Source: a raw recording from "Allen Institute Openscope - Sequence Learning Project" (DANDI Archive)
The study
Head-fixed mice on a running wheel passively watched three 2 s greyscale natural movie clips (A, B, C) while two-photon microscopy imaged four visual cortical areas at two depths each. Random-order sessions came before and after training in the fixed order A-B-C. The collection was made to ask whether cortical neurons come to predict a learned sequence, and whether this is common to several areas.

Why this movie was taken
It is one unselected excerpt of many and may be uneventful. Training session, A-B-C repeats 257-267 of 500, 26 min in, one earlier training session on record. Awake male mouse 684475, 105 days old, Cux2-CreERT2;Camk2a-tTA;Ai93(TITL-GCaMP6f); lateromedial visual cortex (LM), 270 µm deep. GCaMP6f in upper-layer excitatory neurons brightens when a cell fires. Left: fluorescence. Right: dF/F against each pixel's median in this clip, 0% black to +44% white; flickering speckle is noise. Clips run back to back: A starts at -1.2 s, B at 0.8, C at 2.8, A at 4.8, and so on, each order repeating about every 6 s. Recorded running speed is 0 throughout. 142 frames over 59.26 s, about 0.42 s apart, each averaging 4 raw frames, so fast changes are blurred. 1.21 µm per pixel. Motion-corrected and smoothed; the authors' cell segmentation failed here.

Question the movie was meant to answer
Which cells, if any, change in brightness, when, and does this bear any relation to the clip being shown?

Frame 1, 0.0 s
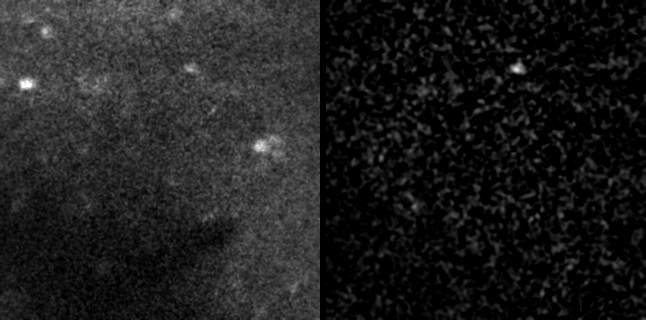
These are upper-layer excitatory neurons of LM, a higher visual area that receives much of its input from primary visual cortex. When such a neuron fires, calcium enters through voltage-gated channels and binds GCaMP6f, which brightens within tens to hundreds of milliseconds and then dims over several hundred as calcium is pumped out. The glow therefore lags and smooths the spikes. The experiment asks whether these cells follow the content of clips A, B and C, or come to anticipate the learned order through local and feedback connections.

At this moment, 1.2 s into clip A, the population is nearly silent. A single compact source in the upper middle of the tissue stands clearly above its own median, so this cell, or a process of it, has probably fired recently. The other bright bodies, including the brightest near the left edge and the pair at right, show no matching dF/F rise: their glow is near its usual level, perhaps from strong indicator expression, high resting calcium or autofluorescence. The dim lower-left tissue is probably shadowed by an overlying blood vessel, so activity there would be harder to detect. One event during A cannot show tuning; it would need to recur on later A presentations about every 6 s.

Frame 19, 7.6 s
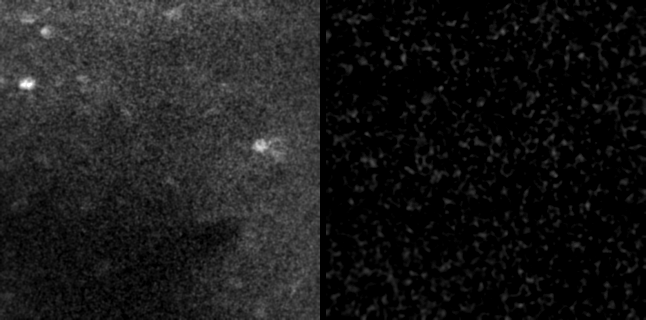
LM is signalling sparsely: different neurons fire briefly one after another while most stay at baseline. The upper-middle source peaks at 0.4 s, 1.6 s into A, and is near its median by 1.3 s. A neuron in the upper-left corner then bursts strongly 1.3 s into B (2.1 s), fades by 2.9 s and fires again 0.6 s into C (3.4 s), just before a lower-central cell lights up midway through C (3.8 s). The upper-middle source rises again at 5.0 s, peaks 0.7 s into A (5.5 s) and is weaker by 6.3 s, when a cell at the top edge and a weaker source at lower right are up. The steady body near the upper-left corner also flashes once, at 5.5 s. By 7.6 s, early in B, no clear source remains.

The quick fading fits short spike bursts followed by calcium clearance. The upper-middle source fires in both A clips, but late in the first and early in the second. Given GCaMP6f's lag, the second rise could come from spikes near the C-to-A change: a response to A's onset, late C or anticipation, or simply spontaneous firing. Two events cannot decide. The corner neuron fires in both B and C, which argues against a preference for one of them.

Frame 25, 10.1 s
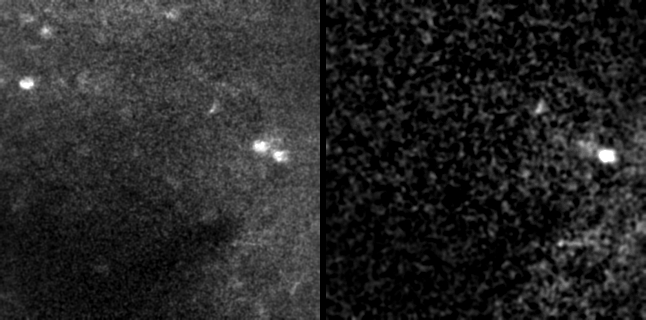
Two neighbouring LM neurons at the right-hand pair fire in turn, the first 1.2 s into B (8.0 s) and fading by 9.2 s. The second, about a cell body farther right, rises abruptly 0.9 s into C (9.7 s) and is still bright at 10.1 s. The brightest body of the pair stays put as the peak changes place, so these are probably two cells rather than one displaced. This part of the tissue is therefore not all fixed glow, as I had suggested.

An upper-left cell, just beside the brightest left-hand body, also lights up 1.6 s into B (8.4 s), is still raised as C begins (8.8 s) and is gone by 9.2 s. It lies about 85 µm from the corner neuron that fired in the previous B, so this is another cell and its first event here. Chance remains possible until it recurs at the same point.

At 10.1 s a broad rise of about 8% at right, with thin process-like streaks and a slender source above the pair, is probably neuropil activity. Resting bodies elsewhere keep their brightness and outline, so a depth shift of the brain is less likely, though a small local one cannot be excluded.

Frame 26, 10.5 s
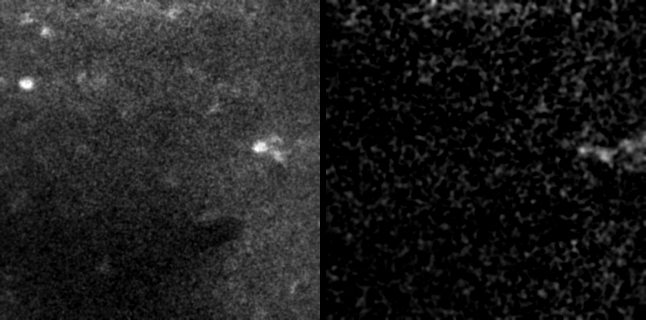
The second neuron of the right-hand pair completes its decline, from about 85% above its median at 9.7 s to about 55% at 10.1 s and 17% at 10.5 s, 1.7 s into C. That course, spread over 0.8 s, is what GCaMP6f shows once a burst ends and calcium is cleared. As the round signal fades it leaves the pair's forked resting outline, modestly raised, and a patch beside it toward the right edge brightens as the thin streaks farther down disappear. The slender source up and to the left of the pair also fades.

These changes share one 0.4 s step, but bodies elsewhere keep their resting brightness and outline. Neuropil activity passing between groups of processes therefore fits better than brain movement in depth. A small local shift cannot be excluded, since zero running does not rule out grooming or twitching. The second neuron's burst at 9.7-10.1 s is probably real, but it is weak evidence for a response to C until it recurs at that point.

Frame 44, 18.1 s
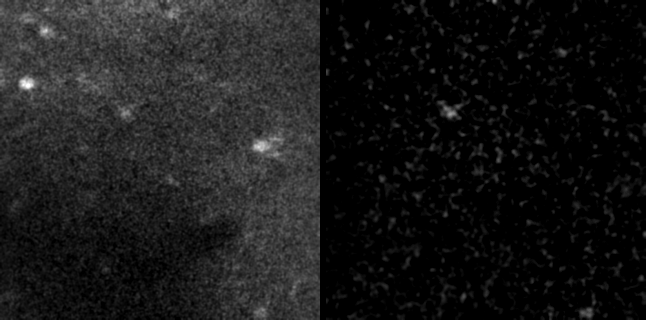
LM is still signalling through brief, scattered bursts, but one cell fires at two C-to-A changes in a row. A central neuron, about 95 µm from the upper-middle source, is up as A begins (10.9 s) and fades by 12.2 s. At the next change it rises at 16.8 s, nearly doubles its brightness 0.4 s into A (17.2 s) and decays by 18.1 s. A source at the bottom edge rises and falls with it this time. With GCaMP6f's lag, the spikes may begin in late C or at A's onset, so late-C content, anticipation, an onset response or chance all remain possible. The upper-middle neuron stays quiet at both changes, so its own link to A is not reliable.

The steady body near the upper-left corner fires strongly just after B begins (13.0 s), together with a small source above it, perhaps its dendrite or a neighbour. Both surges are over by 13.9 s, and the body rises more weakly in mid-C (16.0 s). The upper-left cell that fired late in the last B rises only weakly 1.5 s into this one (14.3 s).

The right-hand pair shows no matching rise in B (14.3 s) or C (15.6 s), weakening the case for tuning there. Streaks at lower right accompany the 16.8 s events and are gone by 18.1 s, as brief neuropil activity would be.

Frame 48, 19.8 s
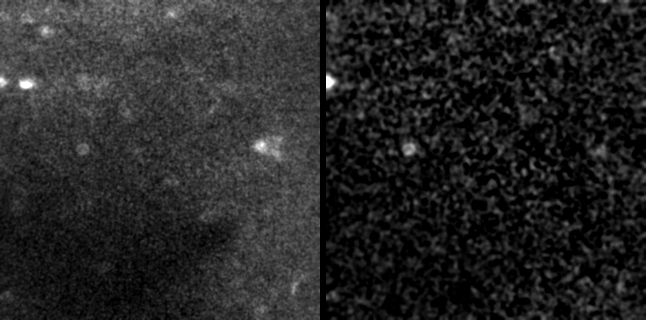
LM stays almost silent across the A-to-B change, then two neurons appear together 1.0 s into B (19.8 s). The central neuron is near its median by 18.5 s, ending its burst within A, and no clear source follows until 19.3 s. The steady body near the upper-left corner, which surged just after B began at 13.0 s, does not do so now, which argues against a reliable response to B's onset.

The new central-left neuron shows a ring with a dim centre, as expected when GCaMP6f fills the cytoplasm but is largely kept out of the nucleus. This marks it as a cell body, probably after a short burst; it lies about 65 µm from the central neuron that fired at A's onset. The other source, at the left edge, is far stronger and had also risen more weakly 1.3 s into the first B (2.1 s). Background rises by about 4% across the field, but resting bodies keep their contrast, so shared drive is more plausible than movement in depth. Whether B supplies that drive needs more recurrence.

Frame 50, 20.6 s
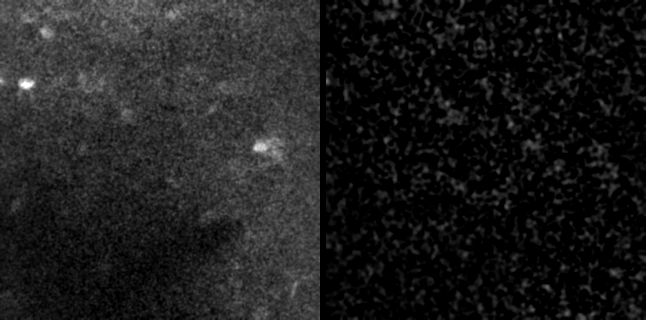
LM returns to near-silence by the end of B, and the two neurons that lit up together lose their signal at different rates. The central-left ring is almost gone within 0.4 s (20.2 s), while the left-edge source is still strong then and nearly at its median at 20.6 s. The edge source's decline fits GCaMP6f decay after a larger burst; the ring probably reports a smaller one.

At 20.2 s, 1.4 s into B, the first right-hand neuron flares by about 30% and is lost by 20.6 s. This is the cell that fired 1.2 s into B at 8.0 s, not the neighbour that rose in C at 9.7 s. Both of its clear events so far fall in the middle or later part of B, but it was quiet in the B between them, so a tie to B is only a possibility.

The small upper-left cell that fired 1.6 s into B at 8.4 s, and weakly 1.5 s into the next, shows no rise at 20.2-20.6 s. It is therefore not firing on every B presentation.

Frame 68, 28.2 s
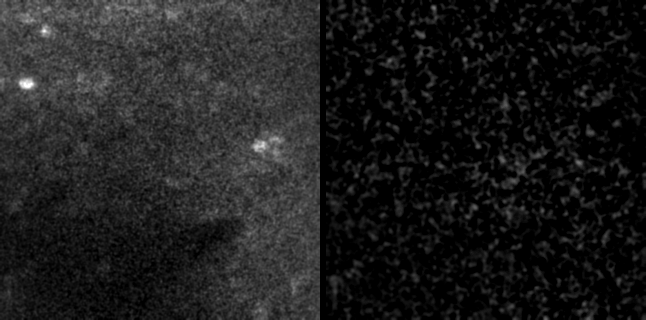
Several LM neurons fire one after another from mid-C into A, and the population then quiets. The central neuron peaks 0.6 s into C (21.4 s) and is fading by 21.9 s as the upper-middle neuron rises. The latter peaks 1.5 s into C (22.3 s), when the left-edge source flares again, and is weak 0.3 s into A (23.1 s). At 21.9 s the upper-middle source resolves into two adjoining parts, so earlier notes may have pooled two neighbouring neurons, or a neuron and its dendrite. Another left-hand cell then fires 0.7 s into A (23.5 s) and fades over the next second.

The upper-middle activity precedes A by at least 0.9 s, weakening a response to A's onset; C content, anticipation and spontaneous firing remain open. The central neuron had fired around two earlier C-to-A changes, so this mid-C burst breaks that timing. The ring-shaped cell rises weakly 1.3 s into the next B (26.1 s), near the phase of its first event, while the small upper-left cell is silent late in that B.

No cell is clearly active 1.4 s into the next C (28.2 s). Resting bodies keep their brightness, so bursts are probably absent, although imaging at this scale misses most one- and two-spike events in this mouse line (PMC8060029).

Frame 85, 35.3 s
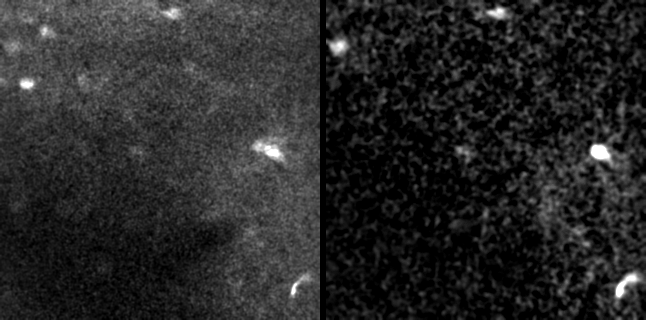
Two LM neurons fire around successive clip changes, and a wider event follows early in the second A. The first right-hand neuron bursts 1.8 s into C (28.6 s) and fades within a second. The upper-middle neuron peaks 0.2 s into A (29.0 s), sags, rises again at 30.3-30.7 s and nears its median by 31.9 s; two peaks mean renewed spiking. Its adjoining part brightens only with the first peak, favouring two neighbouring structures with separate activity.

An upper-left neuron, about 29 µm to the right of the cell that fired late in B at 8.4 s, rises modestly 1.6 s into B (32.4 s) and fades as C begins. The first right-hand neuron starts again 1.7 s into C (34.5 s), before A, so A's onset cannot cause it. Then, 0.5 s into A (35.3 s), its signal climbs further, and a top-edge source, an upper-left-edge source, a weaker central source and a curved lower-right neurite brighten within one frame, as background at lower right rises by about 9%. Resting bodies keep their brightness and outline, so shared firing, perhaps with arousal, fits better than movement in depth. The upper-middle neuron shows no clear rise in this A, so its link to A is not reliable.

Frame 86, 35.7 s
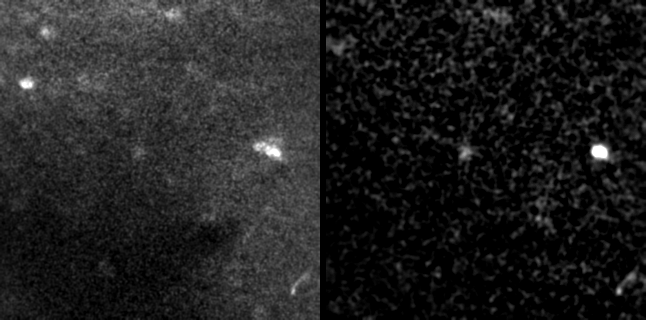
The first right-hand neuron stays strongly active 0.9 s into A, while the other sources that brightened at 35.3 s fall away. The top-edge and upper-left-edge sources and the curved lower-right neurite all drop to about a third of their rise within 0.4 s, a pace close to that of the cleanest single-cell transients here. That common decay fits one brief shared burst followed by calcium clearance. Resting bodies do not dim as it passes, so a movement in depth is less likely, though not excluded.

The right-hand neuron outlasts the shared event, holding about 70% above its median as a compact, rounded body, so it is probably still spiking. It is the cell that fired at 8.0, 20.2 and 28.6 s. Its bursts have now fallen in mid to late B, in late C and across the C-to-A change, which argues against selectivity for one clip. A separate central source, near neither the ring-shaped cell nor the central neuron, remains weakly raised, and the upper-middle neuron is still quiet in this A.

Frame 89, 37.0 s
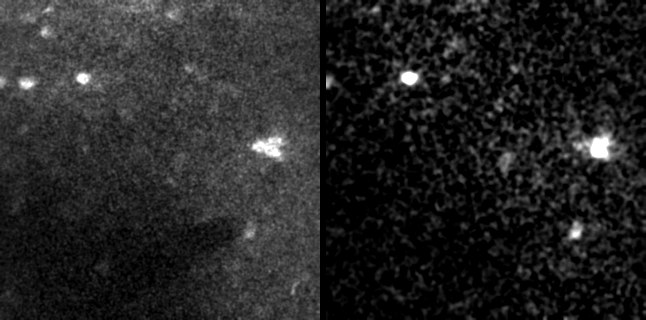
LM moves from one fading cell to several active sources as A gives way to B. The first right-hand neuron dims at 36.1 s (1.3 s into A), consistent with calcium clearance. It then recovers at 36.6 s as the brightest body at its left also rises, and a separate source appears below them beside the dark vessel-like shadow. By 37.0 s the neuron is still strong and the pair's upper arm, about a cell body above it, begins to brighten, so a neighbouring cell or process is probably joining in. Resting bodies elsewhere hold steady, so renewed local firing fits better than movement in depth.

The clearest new burst is in an upper-left cell, which goes from near its median at 36.6 s to about 70% above it 0.2 s into B. The persistently bright body beside it barely changes, which favours real firing. With GCaMP6f's lag and frame averaging, the spikes could belong to late A or just reach B's onset. This is the cell that rose weakly 1.6 s into the previous B (32.4 s), so its timing differs now. It lies about 29 µm from the cell that fired late in B at 8.4 s, so it says nothing about that candidate.

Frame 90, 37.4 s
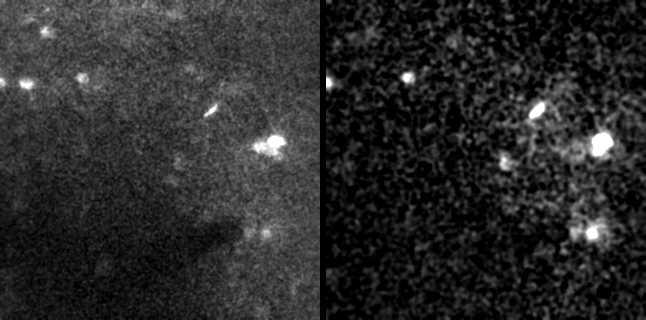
LM passes from the upper-left cell's burst to a cluster of structures on the right side 0.6 s into B. The upper-left cell loses half its signal within 0.4 s while the steadily bright body beside it holds, consistent with a short burst ending and calcium being cleared. A left-edge source brightens further.

A slender, obliquely oriented segment lights up strongly above and to the left of the right-hand pair, where a weaker source was seen at 10.1 s. Its shape suggests a dendrite rather than a cell body, so a dendritic calcium rise is likely. Within the pair the peak moves about 10 µm to the upper arm as the first right-hand neuron declines; a second cell or process is therefore taking over, rather than one body changing shape. Near the vessel shadow, the earlier source weakens as a separate one appears just to its right.

Background around these structures rises by up to 10%, against about 4% elsewhere. Resting bodies do not dim, so local neuropil activity fits better than a depth shift. The cluster is one event early in B, weak evidence for a response to B.

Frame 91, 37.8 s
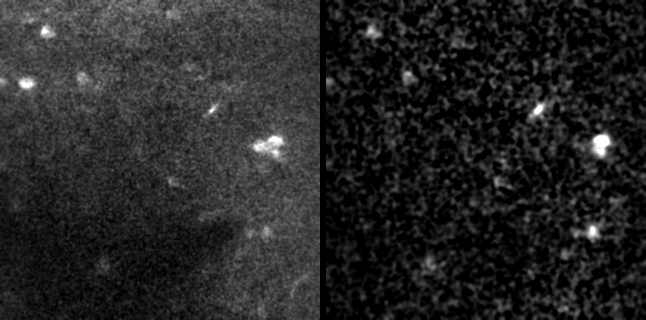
LM's activity is subsiding 1.0 s into B, with the right-hand pair still the most active. Its signal resolves into two adjoining lobes: the upper arm, now dominant, and the first right-hand neuron below it, already well down from its peak. Their different time courses favour two active structures. The upper-left cell keeps fading to a faint remnant, about 0.8 s after its peak, as expected from calcium clearance after a short burst. The source at the left edge drops sharply.

The oblique segment loses about a third of its signal and shortens, and the source beside the vessel shadow shrinks by about a quarter, while the raised local background subsides with them. These are graded declines of the kind calcium clearance gives, with no sign that resting bodies changed focus.

The steady body near the upper-left corner rises by about 20%, as does a dim body in the vessel-shadowed tissue more weakly. The corner body's earlier surges came in early A (5.5 s), at B's onset (13.0 s) and in mid-C (16.0 s), so this rise is poor evidence for a time-locked response.

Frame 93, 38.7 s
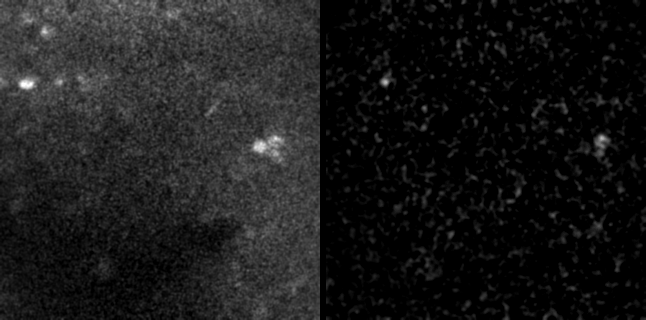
LM falls almost silent by the end of B, as the right-hand pair's long burst finally clears. The upper and lower lobes are about equal at 38.2 s; by 38.7 s, just before C starts, the lower one is nearly gone and the upper one remains modestly raised. The lower neuron thus peaked and cleared first, which again favours two structures. This decline fits calcium removal after spiking stops.

The oblique segment fades to near its median but stays faintly visible as a thin line. A smooth decline over three frames fits a falling dendritic calcium signal. Background dF/F drops across the field, which makes the quieting look more abrupt.

Against this decline, a small source between the steadily bright left-hand body and the fading upper-left cell emerges weakly at 38.2 s and stands out 1.9 s into B, about 16% above its median. It sits where the small upper-left cell fired 1.6 s into B at 8.4 s and weakly at 14.3 s, so it is probably the same neuron, firing late in B again. It was silent late in the three B clips between.

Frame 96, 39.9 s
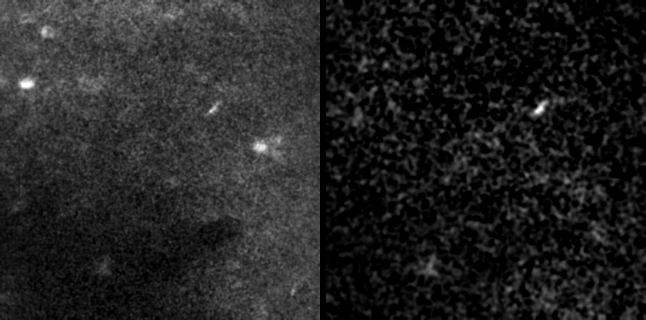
LM's few active sources turn over quickly as C begins. The first right-hand neuron and its upper neighbour are close to their medians 0.3 s into C (39.1 s), completing calcium clearance, and the small source that stood out late in B is fading, gone by 39.9 s.

A left-edge source, lower than the one active in B, then starts weakly at 39.1 s, peaks about 35% above its median at 39.5 s and is lost by 39.9 s. A brief burst explains this, since other small transients here also clear within a frame or two. In the vessel-shadowed tissue, a dim body rises modestly over the last two frames.

The oblique segment, barely visible at 39.1 s, recovers faintly and becomes the strongest source 1.1 s into C. A renewed dendritic calcium rise would explain this. Background dF/F climbs by a few per cent too, but resting bodies hold steady, so local activity is likelier than a depth shift. Having brightened at 10.1 s in C and 37.4 s in B, the segment is not selective for one clip.

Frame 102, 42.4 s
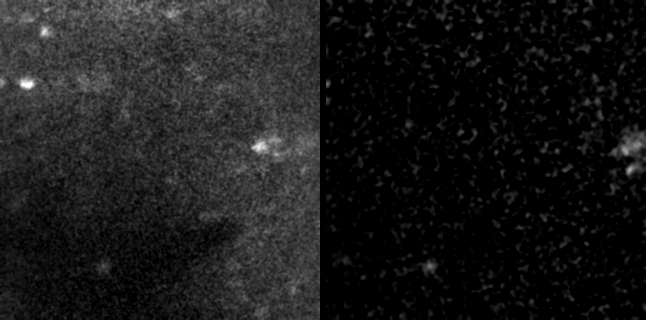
A neuron in the vessel-shadowed tissue produces one of the clearest calcium transients so far while LM stays otherwise quiet. Already slightly raised at 39.9 s, it jumps to nearly 50% above its median by 40.3 s, 1.5 s into C, then declines over about 2 s to a faint remnant late in A. It stays round and in place while background dF/F rises and falls, so a real burst is more likely than a depth shift. The tail is long for GCaMP6f, suggesting a large calcium load or some continued spiking. Its main rise precedes A, excluding a response to A's onset, but it made no such rise in earlier late-C periods, so a tie to C or anticipation of A is unsupported.

The oblique segment falls back within 0.4 s (40.3 s), as a small dendritic calcium signal would.

At 42.4 s, 1.6 s into A, a broad patch and a compact spot below it appear abruptly beyond the right-hand pair. The patch lies where one brightened late in C at 10.5 s, so the same local group of processes has probably fired again, at a different point of the sequence.

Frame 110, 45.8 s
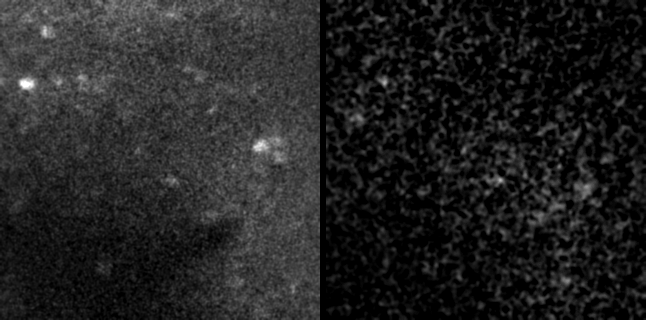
One upper-left neuron dominates this stretch with a strong, brief burst late in B. It rises modestly at 44.1 s, is about 86% above its median 1.8 s into B (44.6 s), and falls to a small remnant by 45.4 s and near baseline by 45.8 s. The steadily bright body beside it hardly changes, so spiking followed by calcium clearance fits better than movement. Its position matches the source that stood out 1.9 s into B at 38.7 s and, before that, 1.6 s into B at 8.4 s and weakly at 14.3 s. It has thus risen late in four of eight B clips and clearly at no other time, which makes it a good candidate for B content or anticipation of C, though not a reliable one.

The thin source above the steady corner body flares 0.1 s into B (42.9 s), as at 13.0 s, with little rise in that body. It is down by 43.7 s and up again 1.3 s into B (44.1 s). Resting bodies do not dim meanwhile, so it probably fired twice.

The right-edge patch is nearly gone by 43.7 s. A diffuse lower-right rise and the lower-central cell that fired in mid-C at 3.8 s are up together 1.0 s into C, which fits local neuropil and cell firing.

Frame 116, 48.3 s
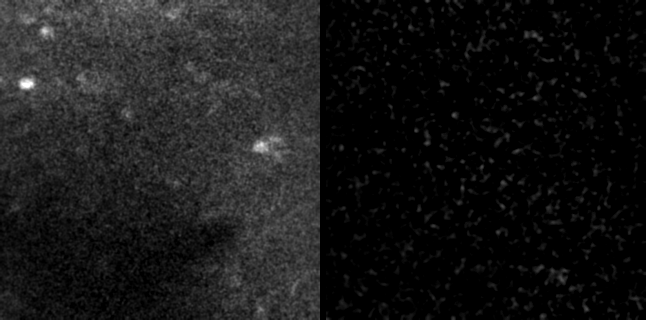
The corner neuron bursts strongly late in C, then a second cell takes over more weakly in A. Lying above and beside the steady upper-left-corner body, it jumps from near its median to more than 40% above it 1.4 s into C (46.2 s). This is the neuron that fired in B at 2.1 s and in early C at 3.4 s, so it is not tied to one point of the sequence. A thin source next to it lights up in the same frame and is lost by 46.7 s while the neuron stays bright; both are low 0.3 s into A. That thin source also flared at 13.0 and 42.9-44.1 s without this neuron, so it may be another cell's process rather than its dendrite. The steady body below hardly changes, favouring real firing.

The central neuron rises modestly 0.3-1.1 s into A and is almost gone by 48.3 s. This is its third burst around A's onset, after 10.9 and 16.8-17.7 s, but it has also fired in mid-C (21.4 s) and stayed quiet at other A onsets. The diffuse patches below the right-hand pair shift and fade by 47.5 s, as neuropil activity might. Background falls at 48.3 s, making the final silence look deeper.

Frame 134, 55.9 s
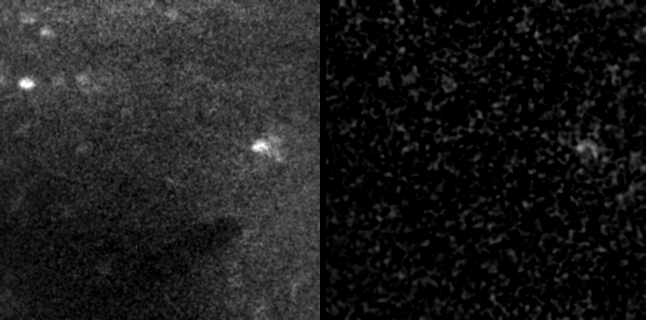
A small upper-left LM neuron fires again late in B, one of the stronger events in an otherwise quiet stretch. Near its median at 50.0 s, it peaks 1.6 s into B (50.4 s, about 34%), is only slightly lower as C begins (50.9 s) and is back at baseline by 52.1 s. Its rise therefore belongs to B and cannot be a response to C's onset. It is in the same place as the cell that peaked at 38.7 and 44.6 s, making three successive B presentations with similar timing. That strengthens the case for B-related drive or anticipation of C, but earlier misses and the fixed clip order leave those two inseparable here.

Other cells fire singly. A central-right source flashes 1.2 s into B (50.0 s) and is gone by the next frame. The corner neuron bursts 1.6 s into C (52.5 s), close to the phase of its 46.2 s burst, though it first fired in B. A rounded source below the steadily bright left-hand body rises modestly 0.6 s into A (53.4 s) and is gone by 54.6 s. The brightest body of the right-hand pair then rises with an arch beside it 1.0 s into B (55.9 s), probably local firing, as resting bodies elsewhere are unchanged.

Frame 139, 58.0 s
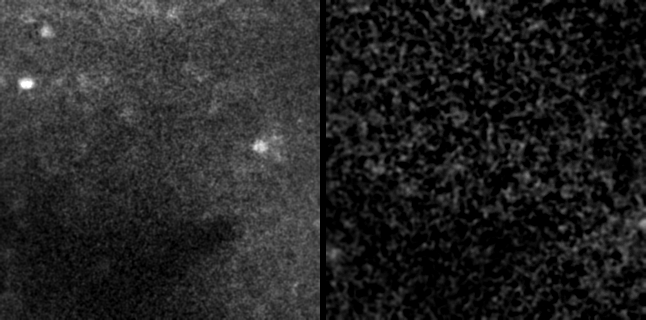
The small upper-left LM neuron repeats its burst late in B, the strongest link to the sequence in this excerpt. It rises 1.4 s into B (56.3 s), peaks 1.8 s into B (56.7 s, about 57%), then dims over the next three frames as calcium is cleared, while the steadily bright body beside it holds. It is in the same place as the cell that peaked at 38.7, 44.6 and 50.4 s, making four successive B presentations. With 8.4 s and a weak rise at 14.3 s, it has now risen late in six of ten B clips and clearly at no other point. Its rise begins before C, so C's onset cannot cause it; late-B content or anticipation of C fits, but the fixed order cannot separate them, and four misses show it is not reliable.

The central neuron brightens 0.3 s into C and is a compact, rounded body about 33% above its median 0.7 s into C, a separate burst like its mid-C one at 21.4 s. By 58.0 s it is almost at its median. A modest transient can clear that fast, and resting bodies do not dim, so no focus shift is needed to explain it.

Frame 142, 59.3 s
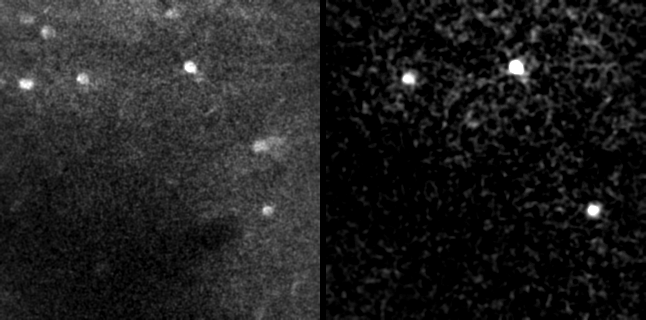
LM moves from near-silence to three strong bursts around the C-to-A change. The upper-middle neuron and a compact source below the right-hand pair rise together about 0.1 s before A (58.8 s). Both are much brighter 0.4 s into A, when an upper-left neuron joins abruptly.

Given GCaMP6f's lag, the first two probably began spiking late in C, though frame averaging blurs the boundary. The upper-middle neuron was also bright near this change at 5.0 and 29.0 s, so late-C content or anticipation of A remains possible. Its silence at most other A onsets, including 10.9, 16.8 and 35.3 s, and its rise in C at 21.9-22.3 s show that any such link is loose, and the fixed order cannot separate the two. The lower source has not fired clearly before, so it offers no test of timing.

The upper-left neuron is the one that burst at the A-to-B change at 37.0 s and rose weakly late in B at 32.4 s, not the small late-B cell about 29 µm to its left. Its three rises share no single point of the sequence. Resting bodies hold their brightness at 59.3 s, so these are probably real bursts rather than movement in depth.

